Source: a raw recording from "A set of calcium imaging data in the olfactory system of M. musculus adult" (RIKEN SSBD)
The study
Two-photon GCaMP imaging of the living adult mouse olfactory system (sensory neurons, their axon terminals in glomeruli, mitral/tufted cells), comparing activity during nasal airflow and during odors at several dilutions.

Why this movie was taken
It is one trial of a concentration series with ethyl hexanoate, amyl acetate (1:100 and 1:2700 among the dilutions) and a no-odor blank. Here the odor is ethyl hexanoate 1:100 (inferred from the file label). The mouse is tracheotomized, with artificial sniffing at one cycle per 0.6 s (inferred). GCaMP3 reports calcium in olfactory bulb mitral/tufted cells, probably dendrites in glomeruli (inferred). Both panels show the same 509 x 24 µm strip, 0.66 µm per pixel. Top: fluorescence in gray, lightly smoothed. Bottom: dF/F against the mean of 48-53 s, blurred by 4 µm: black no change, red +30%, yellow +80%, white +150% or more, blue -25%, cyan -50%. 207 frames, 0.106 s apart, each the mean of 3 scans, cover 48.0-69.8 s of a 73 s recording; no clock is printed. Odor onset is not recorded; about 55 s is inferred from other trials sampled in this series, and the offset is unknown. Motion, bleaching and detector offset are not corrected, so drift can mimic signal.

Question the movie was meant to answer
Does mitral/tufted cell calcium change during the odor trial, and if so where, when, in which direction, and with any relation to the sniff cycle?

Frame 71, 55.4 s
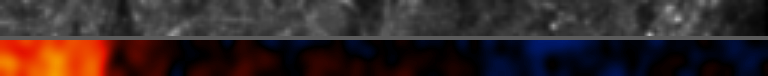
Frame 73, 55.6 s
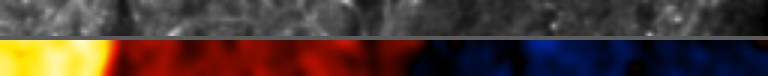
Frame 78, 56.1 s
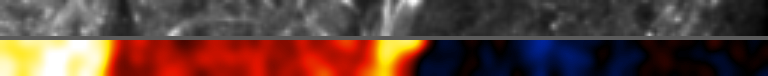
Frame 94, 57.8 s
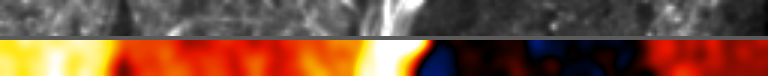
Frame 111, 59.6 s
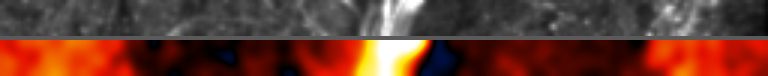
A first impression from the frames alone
The site most suppressed early in the odor later shows the middle stretch's strongest sniff-locked response, which lasts to the end of the record. Seen: within the middle stretch, the drop below the mean at 55.4-57.8 s is strongest at the puncta cluster. From about 60.3 s the same spot gives the largest sniff peaks, about 50-60% at 65.7, 67.5, 68.1 and 69.4 s, with about 25-35% around it. Before the odor the stretch cycled only weakly. From the notes: the phase is unchanged, and neither the blank nor 1:2700 shows the growth. Established: airflow alone can drive receptor neurons, and local inhibition controls mitral/tufted gain. Inference: one set of dendrites is inhibited and then gains a larger response to unchanged airflow, a possible short-lived gain change. Residual odor at this glomerulus, or simply high dF/F sensitivity of this process in both directions, could also explain it.

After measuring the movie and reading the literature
Quieted odor-relay site later brightens and pulses more
In one trial with a strong fruity odor, one stretch of a mouse's olfactory bulb dimmed for about three seconds, then brightened and pulsed about 2.5 to 3 times more with each sniff at nearly its earlier timing, but no more than expected from its brightness.

Mitral/tufted dendrites in a glomerulus respond to odor and, weakly, to airflow, so each artificial sniff leaves a calcium ripple. The first reader saw one spot, suppressed early in a strong ethyl hexanoate trial, later give the largest ripple, and suggested a short-lived gain change after inhibition.

Two tests the gain idea needs came out against it. At the same mean brightness the ripple is not clearly larger than in amyl acetate trials (0.42±0.04, 10 cycles, against 0.36±0.09, 5 cycles). And suppression does not predict growth: tiles that were never suppressed grow 3.5 and 4.2 fold, the most suppressed one 2.3 fold. Across other regions and trials, later growth followed suppression in 2 of 6 cases and its absence in 8 of 13.

The observation itself is real, in 1 of 1 trials. The early minimum and late maximum lie one pixel apart. The cluster falls to -18% with its ripple nearly gone, recovers from about 58 s, steps up at 60.2 s and ends at +65% with a 44% ripple. Drift is under a quarter pixel, a neighboring void is unchanged and the late map resembles response maps from other trials.

But the cluster is a scaled copy of its surround (r 0.97): these are sensitive pixels in a glomerulus that changes as a whole.

One clue survives. All 16 late cycles stay within 30 degrees of the pre-odor phase; in the same pixels and window, amyl acetate 1:100 gives 0 of 16 and 1:2700 gives 3 of 16. This hints that airflow timing still paces the ripple, but a weak ligand could have another phase, so residual odor is not excluded; the left patch stays elevated to the end.

Averaging three scans per frame leaves about 5.6 samples per sniff and dampens the ripple only about 5% (calculated); it cannot create growth or phase. Normalizing to 48-53 s and an unsubtracted detector offset affect dF/F size and comparisons between places and files, including the matched-mean test, but not phase or growth within one place. The excerpt stops at 69.8 s of 73 s, so the end is unknown.

Seen: suppression, reversal, growth, kept phase. Untested: the cause; no odor, airflow or receptor trace exists and there is no repeat of this dose. The nearest paper I opened, PMC11908152, reports glomeruli that switch from suppressed to excited with concentration. What is left as new is a switch within one trial at kept phase. The probable source paper could not be read.

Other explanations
1. Residual or slowly accumulating ethyl hexanoate on this glomerulus's own receptors, about 35%. For: strong dose; left patch stays elevated to the end with altered phase (+84 to +117 deg); Aa 1:100 outlasts its odor here; suppression at low and excitation at high concentration is a published glomerulus class (PMC11908152). Against: signal rises after 62 s; phase stays near the airflow phase. Not decisive: a weak ligand's phase may differ from a strong one's, and the added component (late minus pre) is -19 to -30 deg in the cluster but +8 to +27 deg in the surround.

2. Lasting gain change of the airflow response, about 12%. For: phase kept, ripple x2.5-3.2 for at least 9 s. Against: ripple no clearly larger than amyl acetate trials at matched mean; unsuppressed tiles grow as much; similar suppression at 1:2700 leaves no growth.

3. GCaMP3 nonlinearity or spike threshold amplifying an unchanged ripple on a raised mean: can coexist with all. For: ripple tracks mean over the trial (r 0.87). Against: after 60.2 s the correlation is only 0.36, and ripple relative to current fluorescence still rises (0.17 to about 0.27).

4. Amyl acetate carry-over, about 5%. For: blank swell here. Against: blank swell phase unshifted.

5. Spontaneous slow state change, about 8%: the blank swell is smaller and brief, but one trial cannot exclude it.

6. Focus or display artefact, about 5%. Against: a check, 33 checks. z drift is not fully excluded: structural correlation with baseline falls to 0.92 against 0.99 in the blank, as also happens (0.88-0.95) when the stretch is excited by amyl acetate.

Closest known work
Nearest opened: PMC11908152 (passages). Mitral/tufted glomeruli in awake mice: 92 of 915 categorized are suppressed at low and excited at high concentration. Same: this stretch is suppressed at 1:2700 and finally excited at 1:100. What is left as new: the sign change occurs within one trial, with sniff phase kept. One trial only.

PMC8059884 (passages opened): glutamate input to mitral/tufted dendrites can be facilitating, biphasic (26 of 748 pairs) or slow to return after offset, with matching calcium. Covers slow rises; the passages do not describe suppression followed by growth at airflow phase. It favors receptor-side causes over lateral inhibition for suppression, against my lateral-inhibition candidate.

PMC3578271 (passages opened): juxtaglomerular OFF responses; other cell class.

PMC6397952 (passages opened): mitral/tufted responses to concentration decrements; per sniff, not multi-second.

PMC7378796 (passages opened): sniff locking in GCaMP; odor-evoked phase advance in putative mitral cells.

Passages opened, sequence not found there: PMC8474650, PMC6597857, PMC4672005, PMC5890244. PMC4219419: opened, no match. Iwata et al. 2017: not opened.

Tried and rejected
- Special single process: rejected; cluster is surround x about 2.2 (r 0.97).
- Cluster gains more than its surround: rejected in relative terms (x2.50 against x3.15).
- Suppression predicts later growth: rejected across tiles and regions (2 of 6 suppressed against 8 of 13 not).
- Larger ripple than the mean level predicts: not shown. Cluster slightly above amyl acetate at mean 0.5-0.7, equal at 0.35-0.5 (0.37 against 0.35); surround bins barely overlap.
- Clock error: a first fit at 1/0.6 Hz gave a false drift; at 1.670, 1.672 and 1.674 Hz late cluster phase is -23 to -25, -11 to -17 and 0 to -9 deg, so kept phase holds. Two of 14 tiles exceed or reach 30 deg (+39, +30).
- Drift, repeated frames, saturation: not the cause.
- Absolute brightness across movies: not used; display scaling uncertain.

